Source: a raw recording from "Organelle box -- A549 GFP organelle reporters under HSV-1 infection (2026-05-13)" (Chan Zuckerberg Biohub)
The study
Live human A549 lung adenocarcinoma cells, each well carrying one GFP organelle marker (eight in the set), are left uninfected or given mCherry-tagged herpes simplex virus 1 (HSV-1) at MOI 3, and imaged by spinning-disk confocal every 3 h.

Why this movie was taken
It is one of 15 fields of infected well C3; uninfected well D3 (9 fields) is the control. The collection records organelles, cell shape, nuclei and viral signal together; this field was not chosen for what it shows. Top left: GFP-tagged COG8, a Golgi marker (maximum projection, perhaps not the cells' whole depth). Top right: label-free phase reconstructed from brightfield, one plane. Bottom left: the virus's mCherry, which fills infected cells, one plane. Bottom right: Hoechst (DNA), one plane. Eight frames at 0, 3, 6, 9, 12, 15, 18 and 21 h after virus was added; 0.352 µm per pixel. Fluorescence is shown with gamma 0.7 and fixed contrast; the brightest parts can saturate. Bleaching, drift and focus are uncorrected. Cells can move, divide or detach unseen between frames. Fields of one well may overlap and are not independent replicates.

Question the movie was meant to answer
Do COG8 signal, cell shape, nuclei and viral mCherry change over 21 h after virus is added, and if so when and in which cells?

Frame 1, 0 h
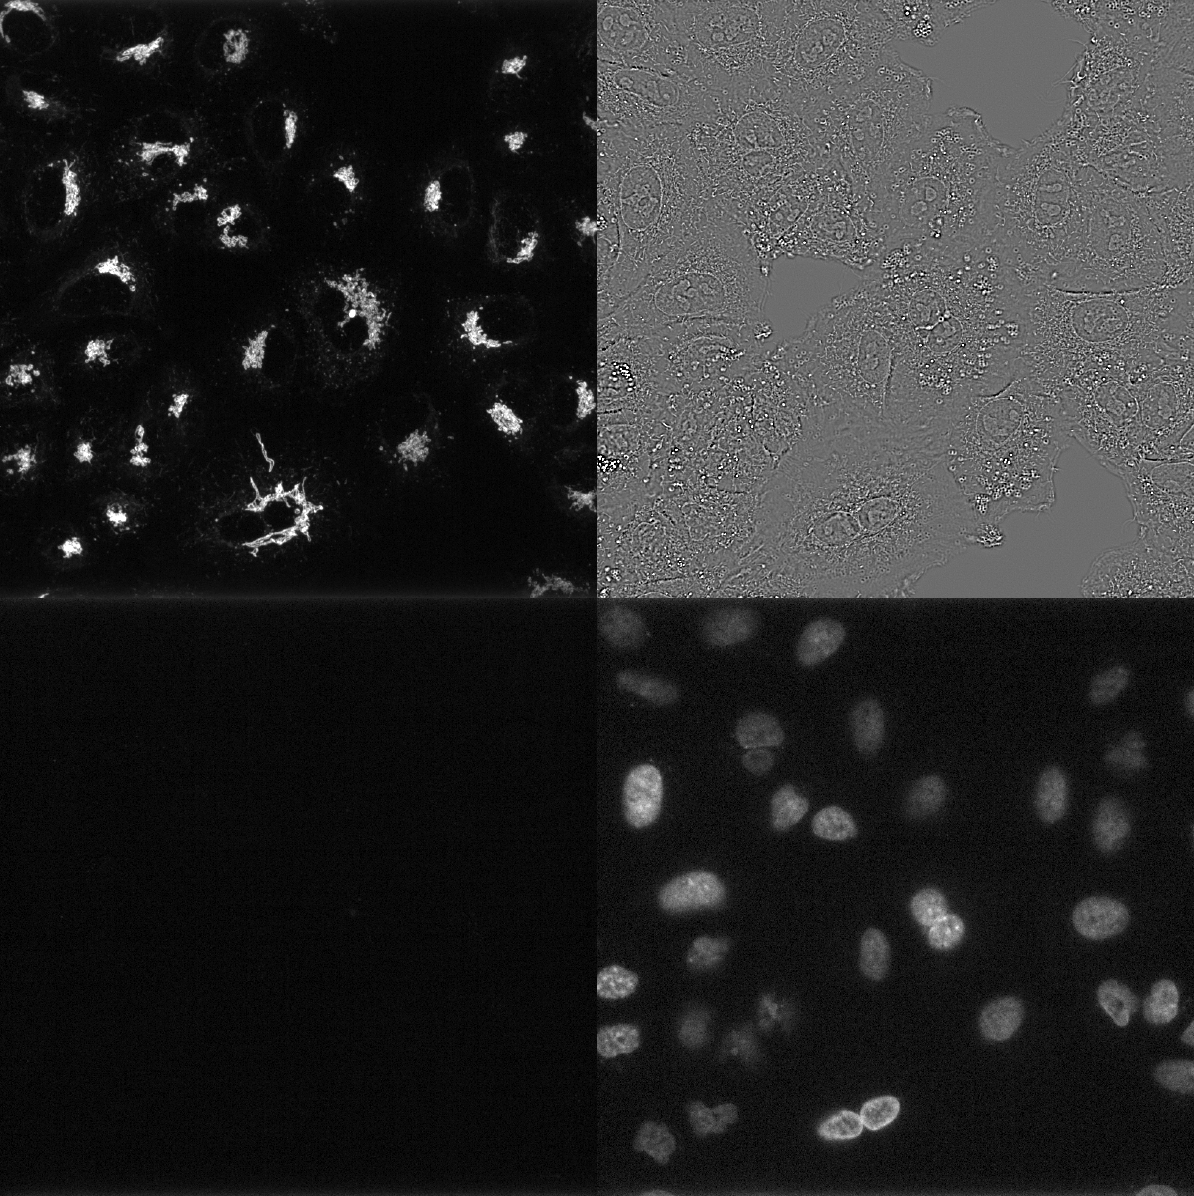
These A549 cells form a flat, nearly continuous epithelial sheet in which each cell normally sorts and glycosylates secretory cargo through one Golgi ribbon, gathered near the nucleus by microtubules and dynein. COG8 belongs to the COG complex, which tethers vesicles recycling enzymes between Golgi cisternae, so its GFP tag reports where that membrane sits. HSV-1 is known from other work to send its capsids along microtubules to the nucleus, replicate its DNA there, and acquire its final envelope on trans-Golgi or endosomal membranes, often dispersing the Golgi. The experiment asks when this happens, and in which cells; mCherry marks cells expressing viral genes.

At 0 h the system is still essentially at baseline. No cell shows clear mCherry, as expected before viral gene expression, though this cannot tell us which cells have taken up virus. Most cells hold COG8 in a compact cluster beside the nucleus, remain spread with thin lamellae bordering the few gaps, and have interphase nuclei. The cells already differ: two large cells appear binucleate, one with tubular Golgi wrapped around its paired nuclei, the other with a looser, granular Golgi, and several nuclei are lobed. Such Golgi and nuclear variety precedes any visible infection, so later changes must be judged cell by cell.

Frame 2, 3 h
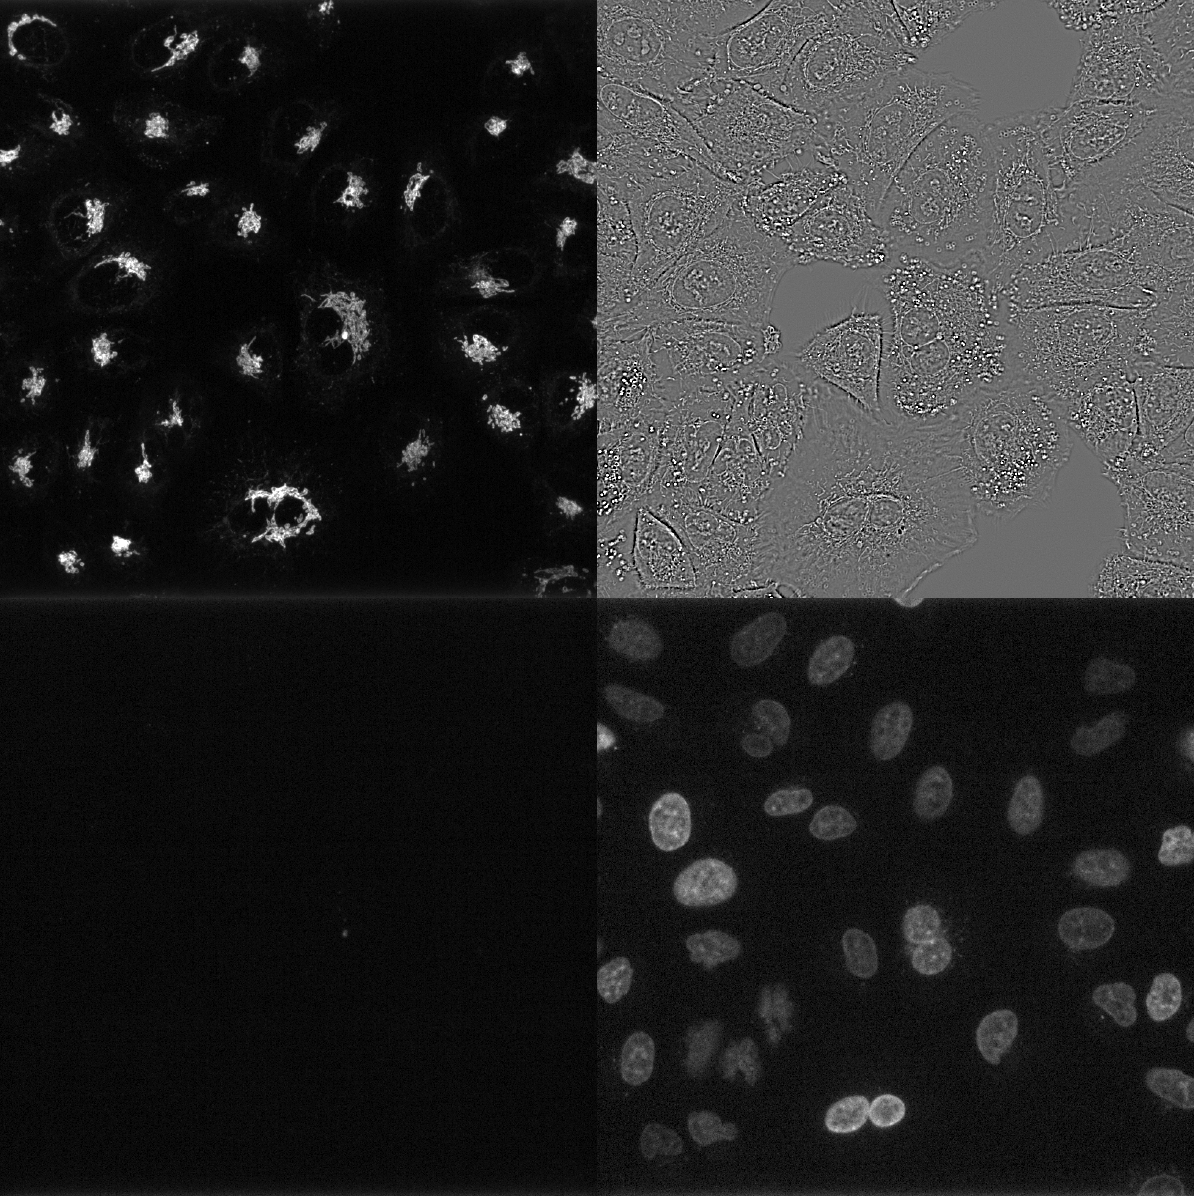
At 3 h the cells remain in the phase before detectable viral reporter expression: none fills with mCherry, although entry and immediate-early transcription could already be under way unseen. The brightest mCherry speck, in the granular binucleate cell, coincides with its brightest COG8 spot and was faintly present at 0 h, so it is probably an autofluorescent body, not infection.

Golgi membranes are remodelling but not dispersing. The other binucleate cell has lost its long COG8 tubule yet keeps its perinuclear ring, while a C-shaped Golgi in a cell near the granular one has become compact. Many clusters now show short tubules, including the one that looked granular, but sharper focus could contribute.

Cell edges move more clearly: the cell beside the central gap has pulled into a compact triangle with fine edge projections, enlarging that gap, probably through actomyosin contraction and weakened adhesion. Ordinary motility could do this as well as early infection. Nuclei remain in interphase, without obvious condensation.

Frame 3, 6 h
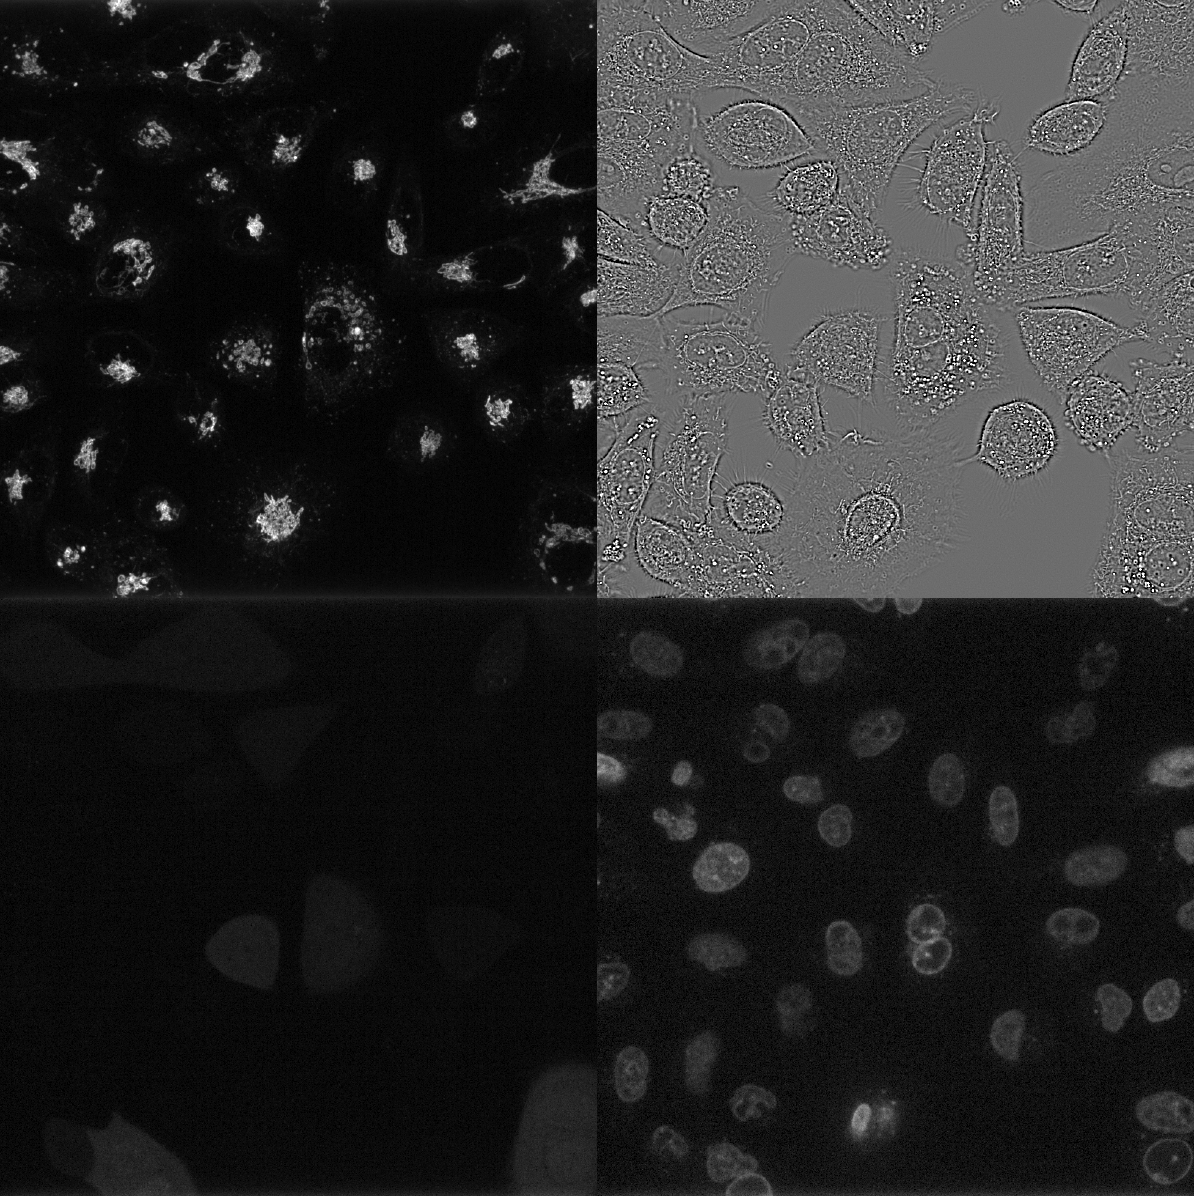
By 6 h, viral gene expression has become detectable in a subset of cells: weak mCherry fills the triangular cell beside the central gap, the granular binucleate cell and several cells near the field's edges. Their timing probably differs with the number of genomes delivered and how quickly each was transcribed; in other cells onset varies by more than 3 h even at MOI 5 (PMC5671993).

Some positive cells have probably fused already. Two cells at the lower right, separated by a clear border at 3 h, now form one evenly filled body with two nuclei. Along the top, cells with separate Golgi at 3 h share a similar mCherry level through a narrow bridge.

Golgi ribbons are breaking up in the two central cells, whose COG8 tubules have become scattered small rings and spots, probably swollen or vesiculated cisternae. The granular cell's paired nuclei and one nucleus of the lower-right body carry DNA mainly at the rim, matching the chromatin margination known when HSV-1 replication compartments expand, though viral DNA is not labelled here.

Adhesion is weakening more widely: cells retract or round up on fine fibres and gaps open, including in cells without detectable mCherry. Rounded cells lack mitotic chromosomes and often keep compact Golgi, so rounding and Golgi breakup are not tightly coupled. The mCherry-negative binucleate cell has also gathered its Golgi ring into a central cluster. Infection below detection or stress could explain these changes.

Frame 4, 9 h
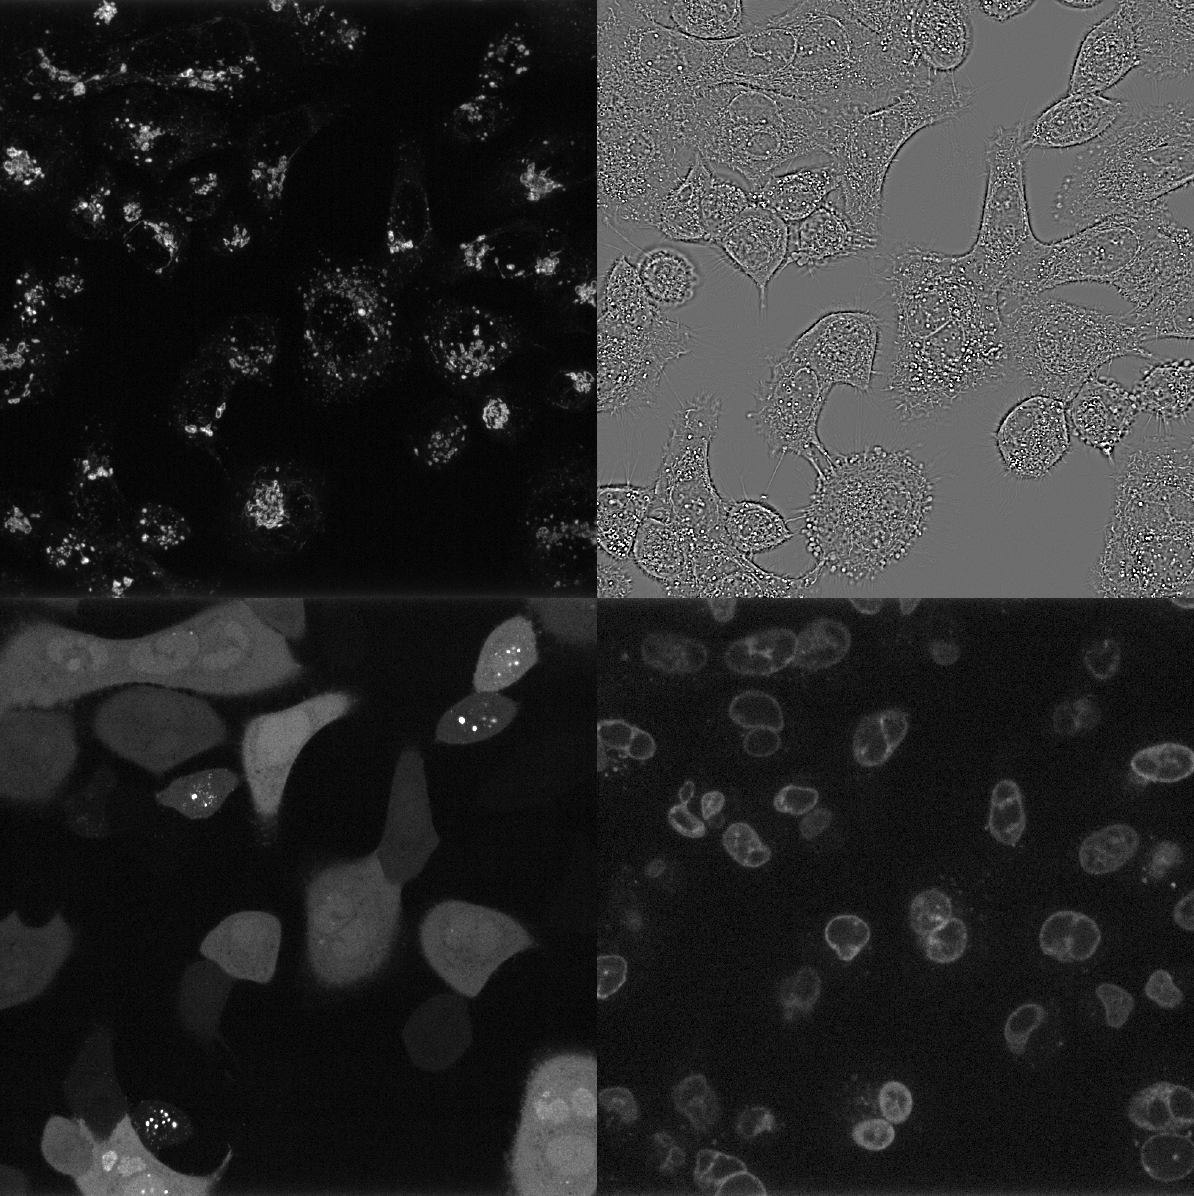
By 9 h, infected cells have moved from first detectable expression into extensive nuclear takeover. mCherry rises steeply in the early-positive cells and appears in many more, consistent with staggered starts. Chromatin is pushed to the rim in most nuclei, often leaving a thin DNA septum between two cleared chambers. Several brightly expressing cells concentrate mCherry in these chambers, strengthening the earlier interpretation of expanding replication compartments. Other, often dimmer cells carry bright mCherry spots overlying the nucleus, possibly local viral-protein accumulations or aggregates; the tagged protein is not specified.

COG8 is breaking into dispersed rings and dots in many positive cells, including the one right of the central binucleate cell, so Golgi breakup now follows viral expression more closely. Two mCherry-negative cells support this: the large binucleate cell and a rounded cell at the right keep clustered Golgi and lack clear chromatin margination. Yet the binucleate cell has withdrawn its broad lamella, so retraction does not require detectable viral expression in the same cell.

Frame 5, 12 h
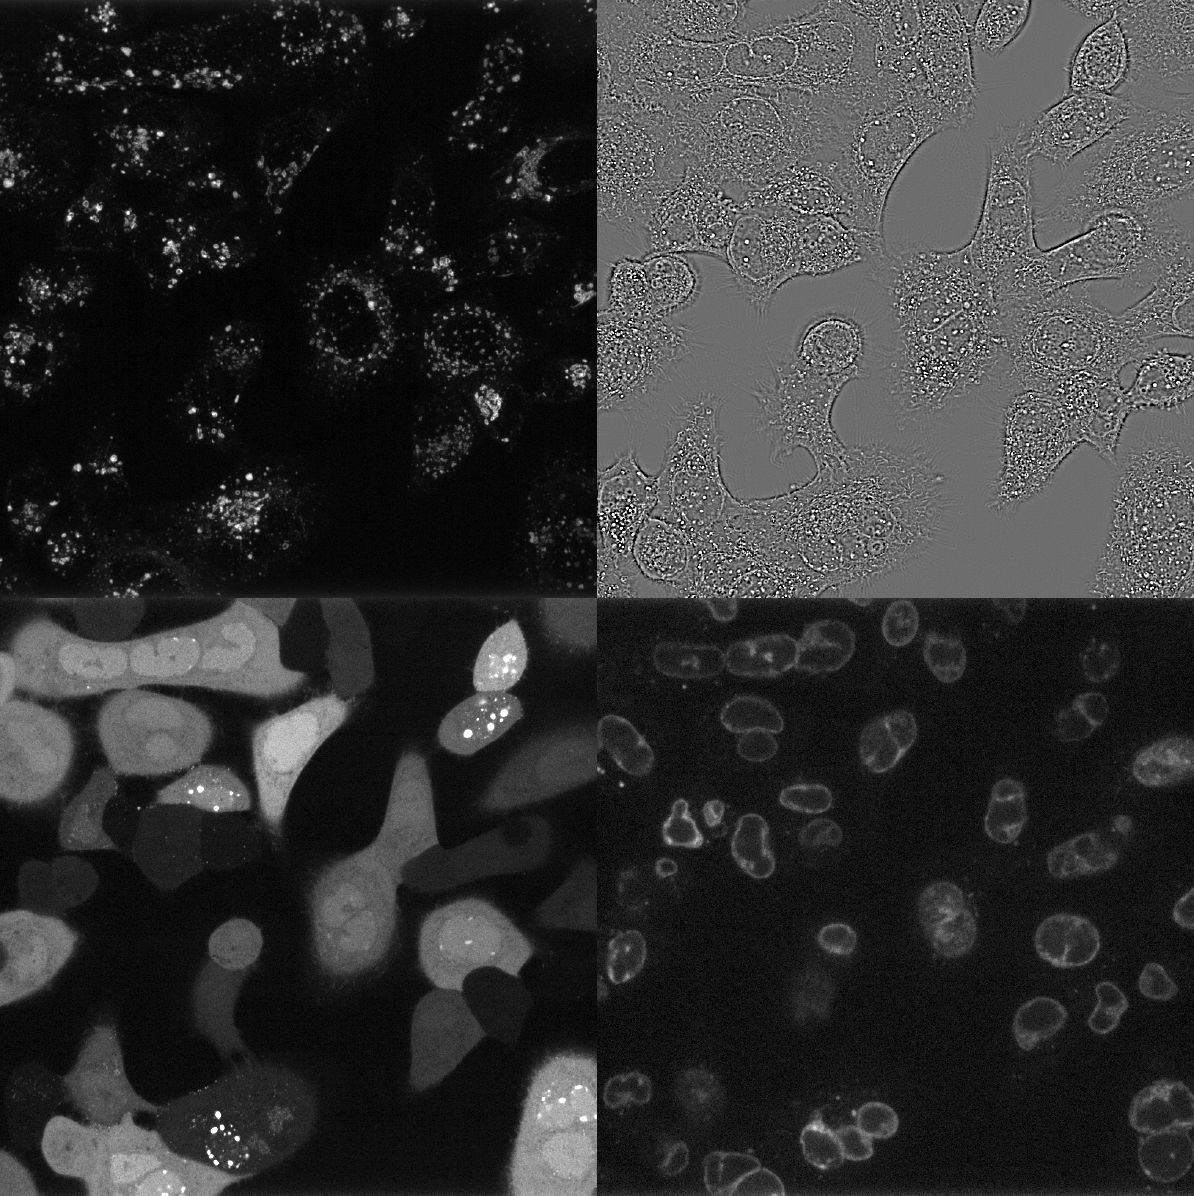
Viral expression is now detectable in nearly every cell, and fusion between infected cells continues. Late onset of the first infection could explain the new positives as well as spread between cells. At 9 h a sharp, roughly twofold step in mCherry separated the central binucleate cell from its dimmer, spire-shaped neighbour. By 12 h that step is gone and nearly one level fills both cytoplasms, as expected if a cytoplasmic opening let the protein mix, probably through viral gB, gH/gL and gD acting at the cell surface. Wild-type HSV-1 rarely fuses cells (PMC5962101), so the strain or these cells may favour it. The large binucleate cell near the bottom, mCherry-negative at 9 h and separated by a gap from the spotted cell, now shares one faint level with it and no visible border, and the spotted nucleus lies against its pair; fusion is likely there too, though overlap could mimic it. Other neighbours keep sharp mCherry borders.

In strong expressers mCherry concentrates further in cleared nuclei, while newly dim cells show later starts. Golgi ribbons fragment further in these strong cells, into dots ringing the central nuclei; the very dim cell at the lower right keeps a compact cluster. Several rounded cells have re-spread, so earlier rounding was partly reversible, while the formerly triangular cell beside the central gap rounds up with a smaller nucleus.

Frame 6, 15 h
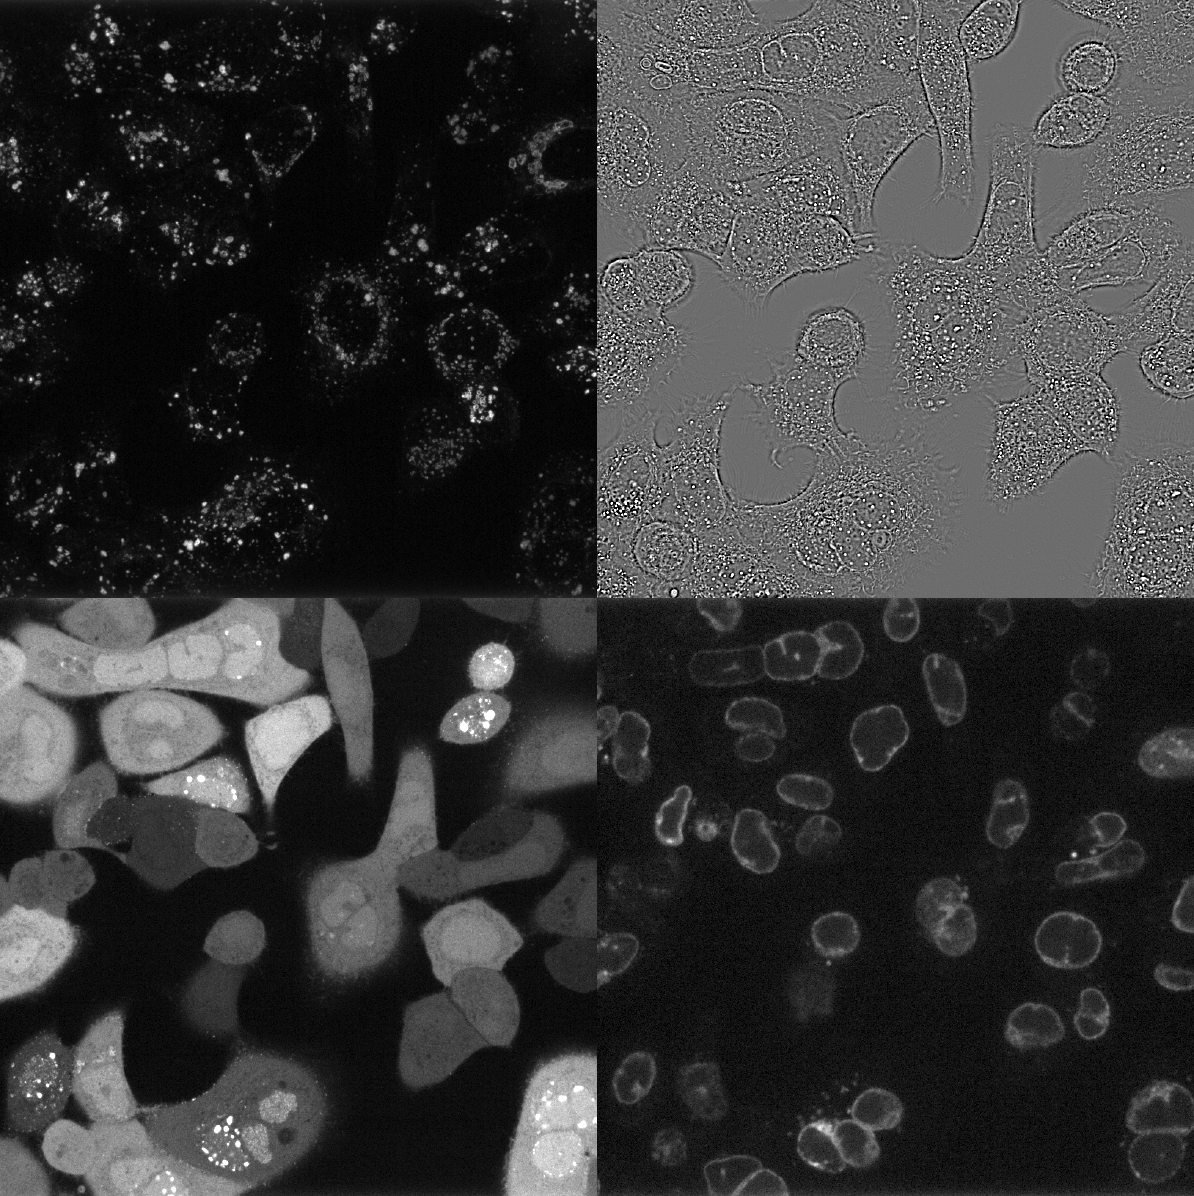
The infection is becoming more synchronous because late-starting cells are catching up. The formerly very dim cell at the lower right now exceeds its attached neighbour in mCherry, whereas the fused central pair rises only modestly. That pair still shares one nearly even level across its join, which supports cytoplasmic mixing.

In the large cell near the bottom, mCherry rises through the cytoplasm and accumulates in two nuclei beside the spotted one, strengthening the case for fusion, though its own viral expression could contribute. Its clustered COG8 now spreads into scattered dots. By contrast, the lower-right late starter keeps a compact cluster, so Golgi breakup probably lags detectable expression. The upper-right edge cell keeps its Golgi beside the nucleus, but its network is splitting into separate rings.

In a second triangular cell, bordering the upper gap, the DNA septum has gone, leaving a single mCherry-filled chamber, probably as replication compartments merge; the cell right of the central pair keeps only a short stub of its septum, already partial at 12 h. The lower-centre cell's nucleus has enlarged again. One upper-right cell rounds up while a spindle-shaped cell extends into the gap; strongly positive cells still retain mCherry, arguing against widespread lysis.

